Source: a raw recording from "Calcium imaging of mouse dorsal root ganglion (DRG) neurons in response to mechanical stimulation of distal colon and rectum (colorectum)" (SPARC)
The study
Mouse colorectum, spinal nerves and attached DRGs (T12 to S1) are kept alive ex vivo in 32–34°C Krebs solution. The colorectum is distended, sheared by fluid flow or perfused with chemicals while a whole ganglion is imaged, to characterise colorectal afferents and locate them among ganglia. VGLUT2 sensory neurons express GCaMP6f (brighter when calcium rises).

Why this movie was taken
One of many recordings across mice, ganglia, layers and stimuli. This is the L6 ganglion of a female mouse, 14.8 weeks, saline group. The stimulus, inferred from the file name, is probably graded distension (15 to 60 mmHg); onset times are not recorded. Widefield; top, fluorescence as deposited, reduced in size; bottom, the aligned field showing each spot's rise over baseline relative to its surroundings (black none, white 4%), lightly smoothed. The bottom panel hides field-wide changes; focus shifts, movement or debris can light it up, and rings or crescents are probably dust. 175 frames, about 0–35 s (timed from this mouse's other recordings), one in 12 kept, so brief events can be missed. Scale not recorded. Only a small share of the neurons serve the colon. Not chosen for content; it may be uneventful.

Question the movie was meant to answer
Do any neurons in this ganglion change calcium during the recording and, if so, which, when and for how long?

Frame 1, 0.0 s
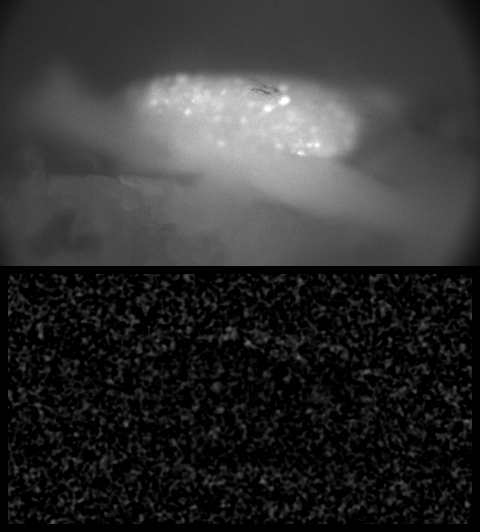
The L6 dorsal root ganglion holds the cell bodies of sensory neurons, each sending one axon branch to the periphery and one to the spinal cord. A few of these neurons probably innervate the colorectum; at this level, colorectal axons are known to travel mainly in the pelvic nerve. When the gut wall stretches, mechanically gated channels in the endings depolarise them, and spikes travel up the axon. Spikes that invade the soma open voltage-gated calcium channels, so GCaMP6f brightens within a fraction of a second and fades over roughly a second or so once firing stops. Distension, if that is the stimulus here, should therefore pick out scattered single somata, with the duration of the signal reflecting how long each afferent fires.

The ganglion now appears quiet. Individual somata stand out against a diffuse glow from deeper, out-of-focus neurons, and the nerve trunk leaves the ganglion as a dimmer band, its axons too fine to resolve. The brightest somata, in small groups along the ganglion's margins, may simply express more indicator, hold higher resting calcium or lie nearer the surface; brightness alone does not mean firing. The rise-over-baseline map shows only fine-grained noise, with no soma-sized spot standing clear, so no neuron is detectably responding yet.

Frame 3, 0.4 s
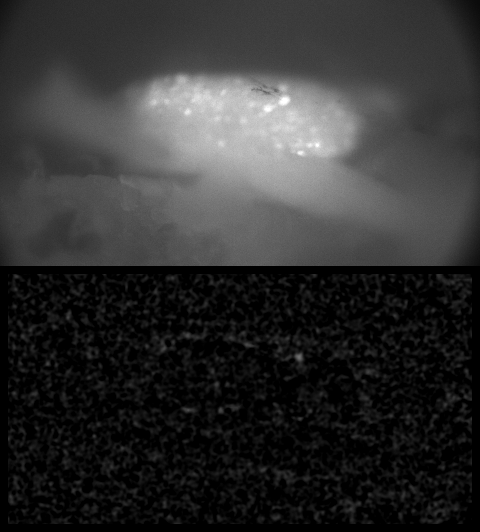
Most of the ganglion's neurons remain quiet, but one soma-sized spot near the brightest somata, close to the ganglion's upper margin, may be starting to rise. It is barely above the noise at first, then reaches about 1.7% over its surroundings by 0.4 s. A few spikes invading one soma could produce a faint GCaMP6f rise of this size, since a single spike can brighten a DRG soma by about 3% (PMC6513768) and out-of-focus glow would dilute the signal of a small or slightly deep neuron.

Tissue movement is the less likely cause here. The ganglion stays in place to within a tiny fraction of a soma's width, and the thin arc tracing its margin is a steady offset from the baseline rather than an edge that is moving now. The spot still lies beside very bright cells, so it is only a candidate, and nothing ties it to colorectal distension.

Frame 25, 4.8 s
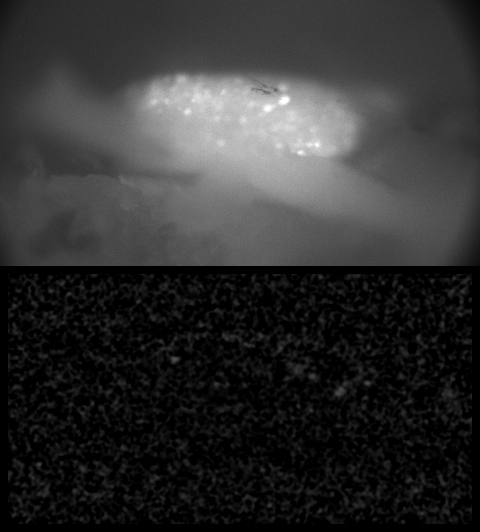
Two small neurons near the brightest somata have probably been firing while the ganglion lay still, and both fall quiet as something begins to pull on the tissue. The candidate near the upper margin peaks at about 2.7% around 2.4 s, dips and partly recovers by 3.6 s, then is lost by 4.8 s. The second spot, just inside the brightest pair, stays compact and is clear at 1.6 s and again at 4.0 s. Uneven rises and falls over fractions of a second fit low-rate, irregular spiking followed by calcium clearance.

The test against movement is cleaner than it looks. The ganglion does not measurably shift until about 4.2 s, when the first neuron's signal has already dropped by about half, so movement did not make these rises. At 4.2–4.4 s a very small shift begins, and a compact soma toward one end of the ganglion and a broader spot at the other start to brighten. A tug through the nerves from a filling colorectum would look like this, but one such coincidence is not proof.

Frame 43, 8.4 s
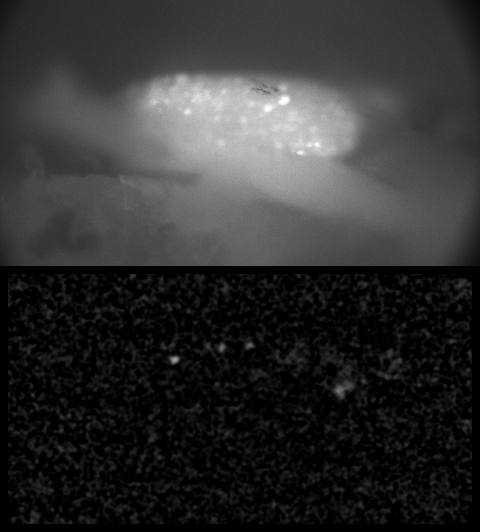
Several neurons are probably now holding raised calcium, which would require continued firing because GCaMP6f would otherwise fade within a second or two. The compact soma toward one end of the ganglion climbs from 4.4 s to about 2.7% at 7.2 s and stays near 2.4%. The broader spot at the opposite end reaches 1.7% by 5.2 s and holds. A small soma between them peaks around 6.4 s and is gone by 8.0 s, while a small soma on the upper margin climbs last, to 1.9% at 8.0 s; another faint one lies beside dark debris.

A small displacement of the ganglion, well under a tenth of a soma's width, began with the first rises and has held level since. A held shift cannot by itself explain sites that rise and fall at different times, and the main ones brighten as single spots without the dark flank that a moved bright edge leaves. The pattern resembles afferents with different firing profiles answering a held distension, which in this laboratory's published protocol lasts 5 s (PMC6513768), but pressure is not recorded here.

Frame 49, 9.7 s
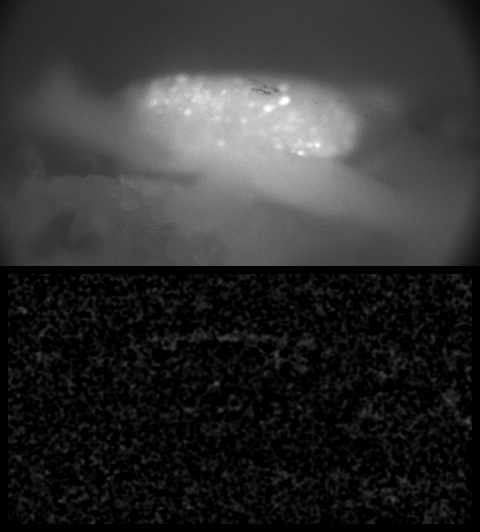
The raised neurons go quiet together as the pull on the ganglion is released, as colorectal afferents would when a distension ends. The slight displacement that began near 4.2 s is gone by about 9.0 s, having lasted close to 5 s. The compact soma, the broad spot and the small soma on the upper margin hold to about 8.6–8.9 s, fall to half by 9.1–9.3 s and are near the noise by 9.9 s. A smooth decline of this kind fits GCaMP6f clearing calcium after spikes stop.

The faint arc along the upper margin returns because the ganglion is back where it lay at the start; it marks the resting position and is not evidence against firing. A signal tied only to position would also vanish now, so the shared ending alone cannot settle the cause. The small soma between them had already fallen silent near 8 s, with the ganglion still displaced, which favours separate neurons. A faint interior speck barely exceeds the noise, so no neuron is now clearly active.

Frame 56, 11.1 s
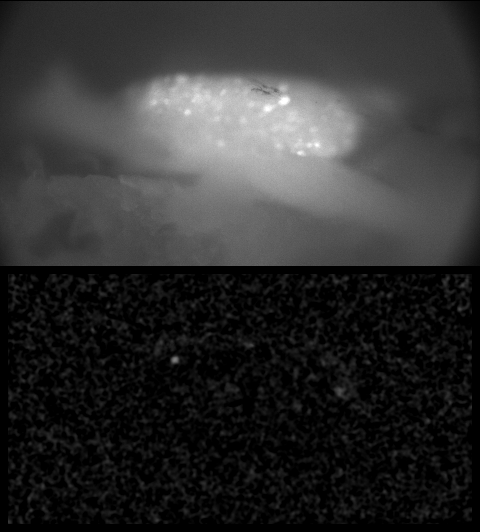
The same neurons begin to brighten again as a second pull displaces the ganglion, so they are probably answering a repeated stimulus. The compact soma at one end of the ganglion and the broad spot at the other start up at 10.5–10.7 s and reach about 1.8% and 1.2% by 11.1 s. The small soma between them follows at about 11.1 s. Spikes opening calcium channels in several afferents would raise GCaMP6f over these fractions of a second.

The tissue has not gone back to a resting position. At about 10.6 s it moves away from rest again, by around a tenth of a soma's width, farther than the first time, and the marginal arc fades because that arc marks rest. The interval from the first displacement is about 6.4 s, as expected from timed steps of rising pressure. Movement and firing still coincide at this onset, so the later course of each cell must separate them. The interior speck has faded, and most neurons stay quiet.

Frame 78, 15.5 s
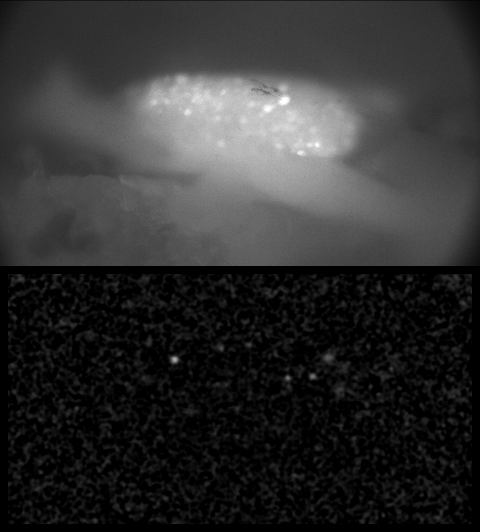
Several neurons fire on through the second held pull, each with its own time course. The compact soma reaches about 3% by 11.7 s, dips to 2.1% near 14.1 s and recovers, so spikes must have kept arriving for over 4 s. The broad spot at the opposite end peaks near 2.2% at 12.1 s and sags to 0.8%, like an afferent that adapts. A small soma near it drops out at 12.5 s and then holds about 2.2% from 13.3 s. The small soma on the upper margin, active in the first pull, rises again to 1.7% at 13.7 s, and the neuron just inside the brightest pair wakes from about 12.5 s.

The displacement stays almost level from 10.7 to 15.5 s, so cells that peak, dip and start at different moments are better explained by separate firing than by movement. Spots at the first four positions also brighten, on a different schedule, when this ganglion is recorded during mucosal shear, which favours responsive neurons. Colorectal afferents are probable, although the pressure itself is not shown.

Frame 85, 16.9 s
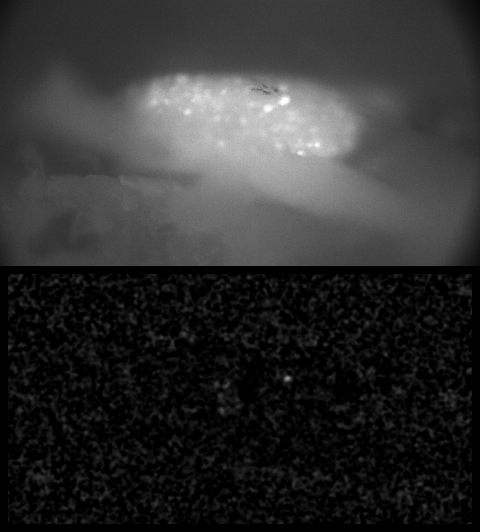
The neurons raised during the second pull fade just after it ends, at the pace expected when afferents stop firing. The ganglion springs back at about 15.5–15.7 s. Signals caused only by position, such as those from dust, fall at once, but the compact soma drops to half only at about 15.9 s and the small soma on the upper margin at about 16.2 s, and both are near the noise by 16.7–16.9 s. Calcium left in the soma after the last spikes would clear over this time; a misplaced cell would not lag.

The neuron just inside the brightest pair behaves differently. It keeps climbing as the tissue returns, to about 2.4% at 16.3–16.5 s, and is still near 2% at 16.9 s. The ganglion is at rest, where this site was dark at 10 s, so displacement cannot explain it. It is probably firing on its own schedule. Faint interior patches beside a darkened zone reappear with the resting position and probably reflect uneven background or dust.

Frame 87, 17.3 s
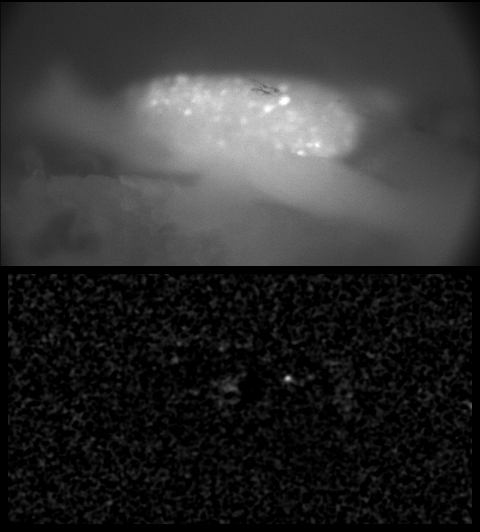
A third pull on the ganglion is beginning, while the neuron just inside the brightest pair continues to fire. That neuron has stayed at 2.0–2.7% since about 16 s, through both the rest position and the new movement, when GCaMP6f should be fading if calcium entry had stopped. Repeated spiking in one soma fits this better than one brief burst.

The ganglion leaves its resting position again at about 17.1 s, some 6.5 s after the previous pull began, so the tug is regular. The compact soma at one end turns up with it, from 0.3% at 16.9 s to 1.0% at 17.3 s, and the broad spot at the other end follows. Faint flecks along bright somata on the upper margin rise at the same moment and are movement signals, so these first tenths of a second cannot yet separate firing from displacement. The interior patch beside a darkened zone wavers with the same shift and need not be a neuron.

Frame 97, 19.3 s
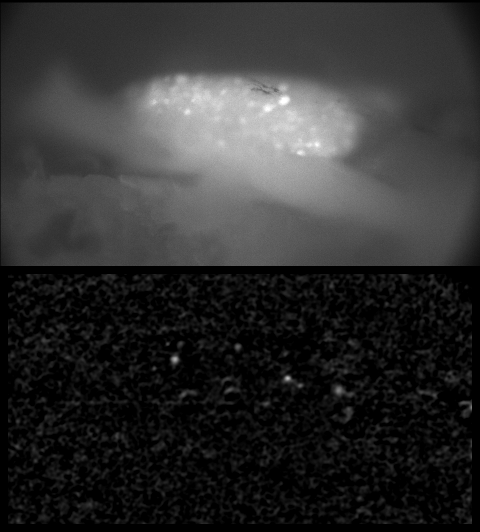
Several neurons are probably active in the third held pull, and the neuron just inside the brightest pair fires in bursts rather than steadily. Its signal falls from 2.7% at 17.7 s to 1.9% at 18.3 s, rebounds to 3.5% at 18.9 s and eases to 2.5% by 19.3 s, about the pace at which GCaMP6f would follow a lapse and return of spiking. The displacement is nearly level through this sequence, so a shift of the tissue does not explain it. A fainter, separate spot beside it has risen to about 1.5%.

The compact soma and the broad spot at the opposite end climb again to 2.0–2.4% within about a second of the pull and hold. They return because the ganglion has been displaced again, by about a third of a soma's width, the farthest so far; the dust crescents now visible mark that displacement. Three pulls have raised the same two cells, each after a quiet interval, which makes a timed colorectal distension the probable drive. The marginal flecks are movement signals, so fresh weak spots there should not be counted.

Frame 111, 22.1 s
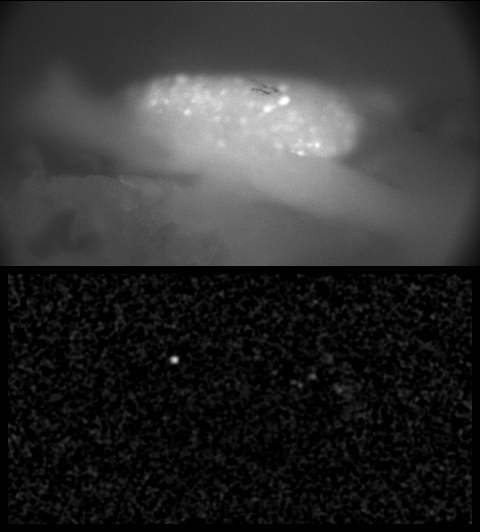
The compact soma at one end of the ganglion probably fires throughout the third pull, with a late increase. Its signal eases from about 2.5% at 19.5 s to 1.5% at 20.9 s without reaching baseline, then climbs within a second to 3.0% at 21.9–22.1 s. A drop and then a return in spike rate would do this. The broad spot declines from 1.8% at 19.7 s to 0.4% at 20.7 s while the pull is still held, and recovers only to 1.0%, as expected of a firing rate that adapts.

A small soma near the broad spot fires in two waves, with peaks at 20.7 and 21.7 s, and is falling by 22.1 s. These cells diverge under an almost constant displacement, so firing is a better explanation than shared focus change. The neuron just inside the brightest pair fades to 0.4% by 21.1 s, ending a run of activity that bridged two pulls and does not follow them. The dust crescents begin to vanish at 22.1 s, so the third pull is ending after about 5 s.

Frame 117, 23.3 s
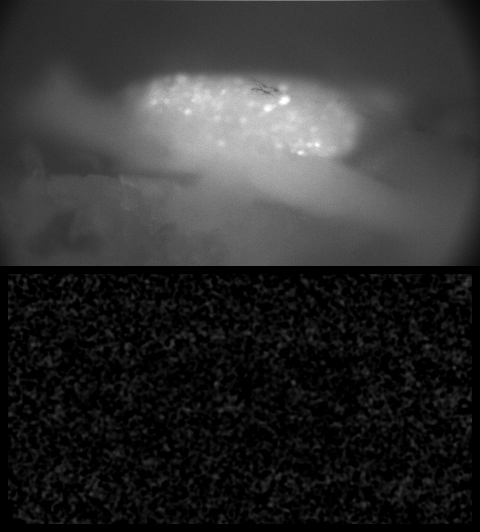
The compact soma has probably stopped firing as the third pull is released, and its calcium is clearing. The displacement ends at about 22.1 s, when the dust signals fall by half. The soma is still at 2.5% at 22.3 s, reaches half at about 22.7 s and lingers near 0.6% at 23.3 s. Once spikes cease, voltage-gated calcium channels close while pumps and buffers lower calcium in the soma, so GCaMP6f should trail the end of the stimulus in this way; a purely positional signal would not.

This completes an episode of about 5 s that began with the pull at 17.1 s, not an isolated one-second burst. The small soma near the broad spot reaches half sooner, at about 22.3 s, and the broad spot is gone by 22.7 s, so the cells decay at different rates. Three episodes have now matched three displacements in timing, which makes distension-driven firing probable, although no pressure record confirms it.

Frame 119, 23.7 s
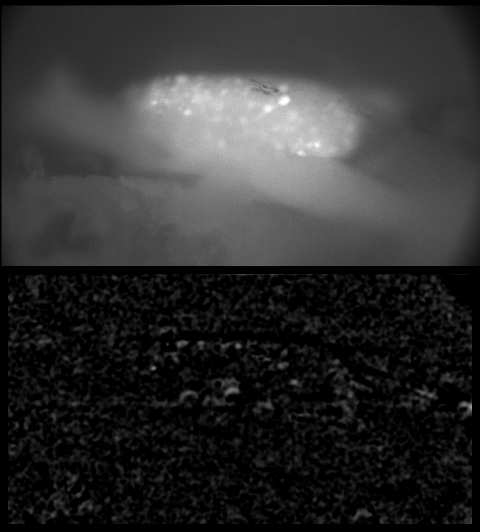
A fourth and much larger pull displaces the ganglion between 23.5 and 23.7 s, so most of the new signals are mechanical. It comes about 6.5 s after the third pull began, in step with the earlier ones, and moves the tissue by more than half a soma's width. The ganglion stays registered because alignment has compensated. A dark band follows its upper margin, with bright flecks along somata there and dust crescents over the interior, and several interior and lower-margin somata blur, indicating a focus change or tilt too.

Four pulls at even spacing, each larger than the last, resemble graded distension of the colorectum, which tugs on the ganglion through the nerves; the published protocol for this preparation uses 15, 30, 45 and 60 mmHg in 5 s steps (PMC6513768). That would make this the strongest step.

The neuron just inside the brightest pair is silent. The faint spot present before the jump, now clearer, is a separate site farther in, and its rise cannot be separated from movement.

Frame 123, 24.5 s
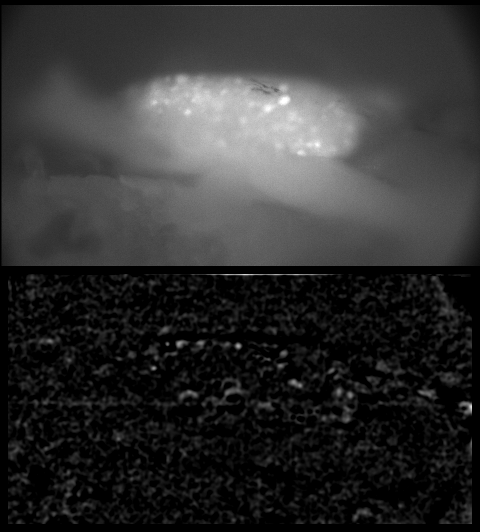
The fourth pull is held, and it raises few of the neurons that answered the earlier ones. The compact soma falls to the noise by 24.3 s, so it either fails to fire in this step or has left the focal plane. The small soma near the broad spot shows a brief rise that peaks at 1.4% at 24.1 s and is already down to 0.5% by 24.5 s, possibly a short burst. The dark band along the upper margin, the flecks beside marginal somata and the fine rings near the lower bright group are all displaced edges.

Two neighbouring soma-sized spots toward the end of the ganglion nearer the brightest pair rise in sequence. One jumps up with the dust signals by 23.9 s and behaves like a movement signal. The other occupies the site of the broad spot that answered each earlier pull, and it climbs more slowly, to 1.8% at 24.5 s. That slower course could be calcium, but the disturbance prevents a firm reading. The elongated signal farther in from the brightest pair is a different site from the bursting neuron, which stays dark.

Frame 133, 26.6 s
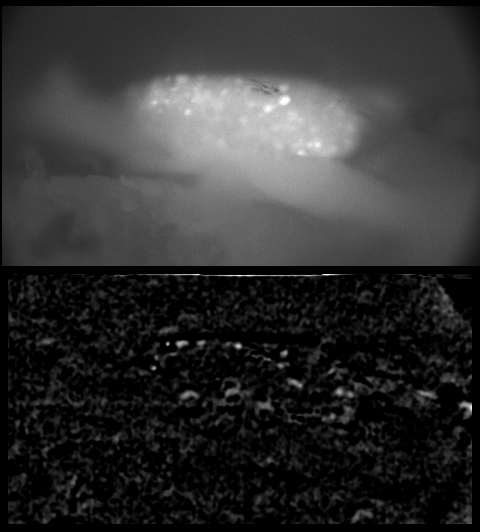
The ganglion remains displaced, and most of its signals are too steady to be read as firing. The marginal flecks, the dark band beside them and the dust crescents hold or grow slightly from 24.5 to 26.6 s. The tissue creeps a little farther, as expected under a maintained pull, probably from a colorectum held distended.

Of the two neighbouring spots, the one that jumped with the tissue stays level with the dust signals. The other, at the site of the broad spot, climbs to 2.2–2.4% by 25.1–26.6 s. Slowly adapting colorectal afferents are known to fire throughout a held distension, and this site rose in the three earlier pulls, so it is the best candidate for firing now, though low-confidence while edges are misplaced. A small spot just below them strengthens by 25.7–26.1 s with the creep and is not counted. The compact soma stays dark. The neuron just inside the brightest pair shows at most a faint rise, to 0.8%, and the elongated signal near it is another site.

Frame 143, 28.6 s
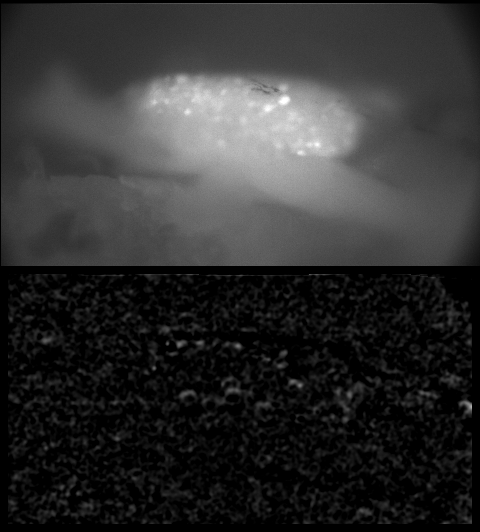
The fourth pull is released between 28.2 and 28.6 s, about 5 s after it began, and the ganglion moves abruptly back toward its resting position. The recording's edge shifts, the marginal flecks and dark band are much fainter, and interior and lower-margin somata look crisper again. Dust crescents and the elongated signal near the brightest pair remain, so the return is incomplete. The equal length of the four displacements supports a timed distension rather than handling.

The two neighbouring spots part company before the release. The one that tracks movement stays near 1.9%, while the other, at the site of the broad spot, sags from about 2.4% at 26.6 s to 1.5% at 27.8 s as the dust signals still grow. A firing rate that adapts under a held stretch would decline like that. Both then drop together with the tissue, so this fall does not show calcium clearance, and a response there remains only probable. The small soma nearby brightens faintly, to 1.0%, at 28.2 s. The compact soma has stayed dark throughout this step.

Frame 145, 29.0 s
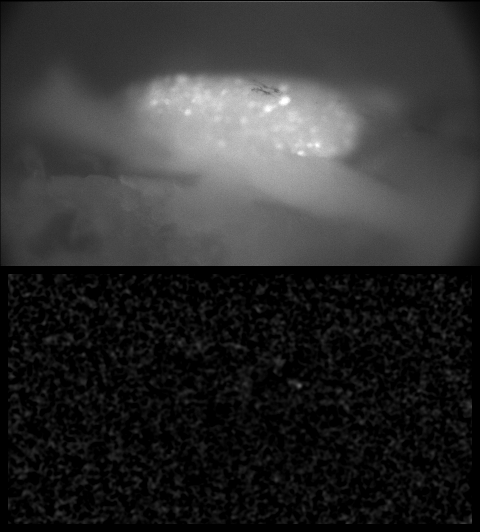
The ganglion has almost finished returning to its resting position, and the movement-related signals are vanishing with it. The dark band along the upper margin is gone by 28.8 s, and the marginal flecks and dust crescents are much weaker by 29.0 s. The two neighbouring spots fall with them, as expected if their last decline is mainly mechanical. The near-complete recovery suggests that the tissue was displaced elastically and then released, probably as the colorectum emptied.

The clearest survivor is a spot about one soma's width from the neuron just inside the brightest pair, a separate site that also appeared during the third pull. It still stands at 1.3%, about two thirds of its held level, while most of the movement signals have lost well over half of theirs. Lingering calcium after firing would trail like this, and an afferent that answers only stronger distension is one possibility. Its elongated shape and very bright neighbours leave a residual offset as a good alternative. The bursting neuron beside it remains silent.

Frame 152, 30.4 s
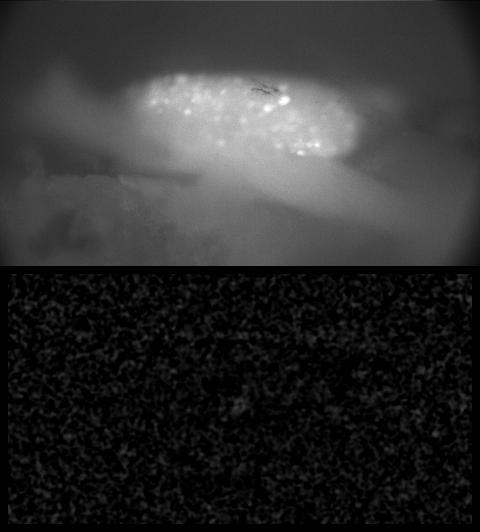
The last candidate left by the fourth pull fades, leaving the ganglion without a detectable active neuron. The spot near the bursting neuron weakens from 1.3% at 29.0 s to 0.9% at 29.4 s and 0.4% at 29.8 s. If spikes had stopped, closing calcium channels and continued clearance could dim GCaMP6f at this pace. A residual offset settling beside very bright cells would look similar, so this decay adds only weak support for firing.

A faint, diffuse patch returns in the lower interior by 29.8 s, beside a darkened zone, and lingers to 30.4 s. It was also present whenever the ganglion lay at rest earlier and disappeared during the larger displacements, so it belongs to the resting position, probably uneven background or dust, rather than to a deep neuron. No group of neurons starts to fire as the pull ends, so nothing here indicates an off-response, and the quiet matches the gaps after the earlier pulls for the cells that follow them.

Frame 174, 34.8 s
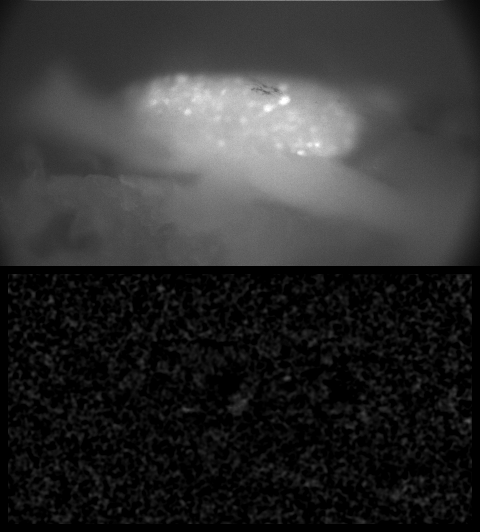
The ganglion stays at rest after the fourth pull, and one neuron resumes weak activity. The compact spot that appears at 33.4 s, reaches about 1.3% at 33.8 s and is weaker at 34.6–34.8 s is the neuron just inside the brightest pair, which also fired before the first pull and in bursts from about 13 to 20 s. Because it brightens with the tissue at rest, as well as during pulls, its firing is probably ongoing or irregular rather than driven by stretch.

The diffuse patch in the lower interior waxes and wanes in place beside its darkened zone, and a second darkened zone appears nearer the end by the brightest pair. Both are broader than a soma and go with the resting position or slow drift, not with a deep neuron.

Across the movie, the compact soma rises in the first three of four evenly spaced pulls and decays after each, and several other somata respond with their own timing. These are probably colorectal afferents answering distension, although the pressure record is missing and weak or brief firing could have been missed.

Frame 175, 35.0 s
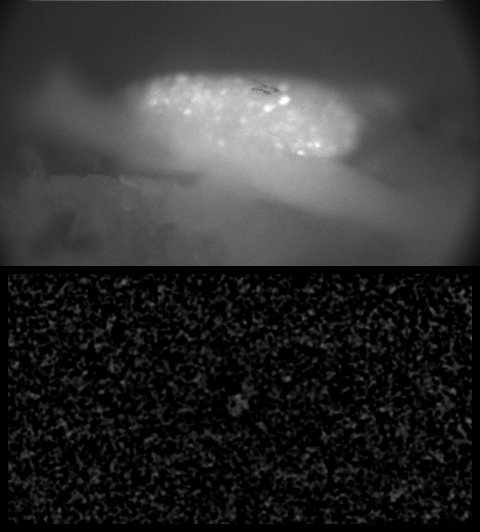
The ganglion's neurons show no new calcium response in the last 0.2 s. The map's grain coarsens everywhere, including over areas with no somata, so this is extra noise, perhaps from less smoothing at the recording's end, rather than many neurons brightening. The diffuse patch in the lower interior stays in place, while the darkened zones beside it and near the brightest pair are harder to make out against the grain, which need not mean the tissue has moved.

The neuron just inside the brightest pair is still faintly raised, though barely above the noise. Low-rate firing could hold its calcium there, as it did before the first pull, but the recording stops before a decay could confirm it. The compact soma and the other neurons that brightened during the pulls are dark, as expected of stretch-driven afferents once the gut is no longer distended.

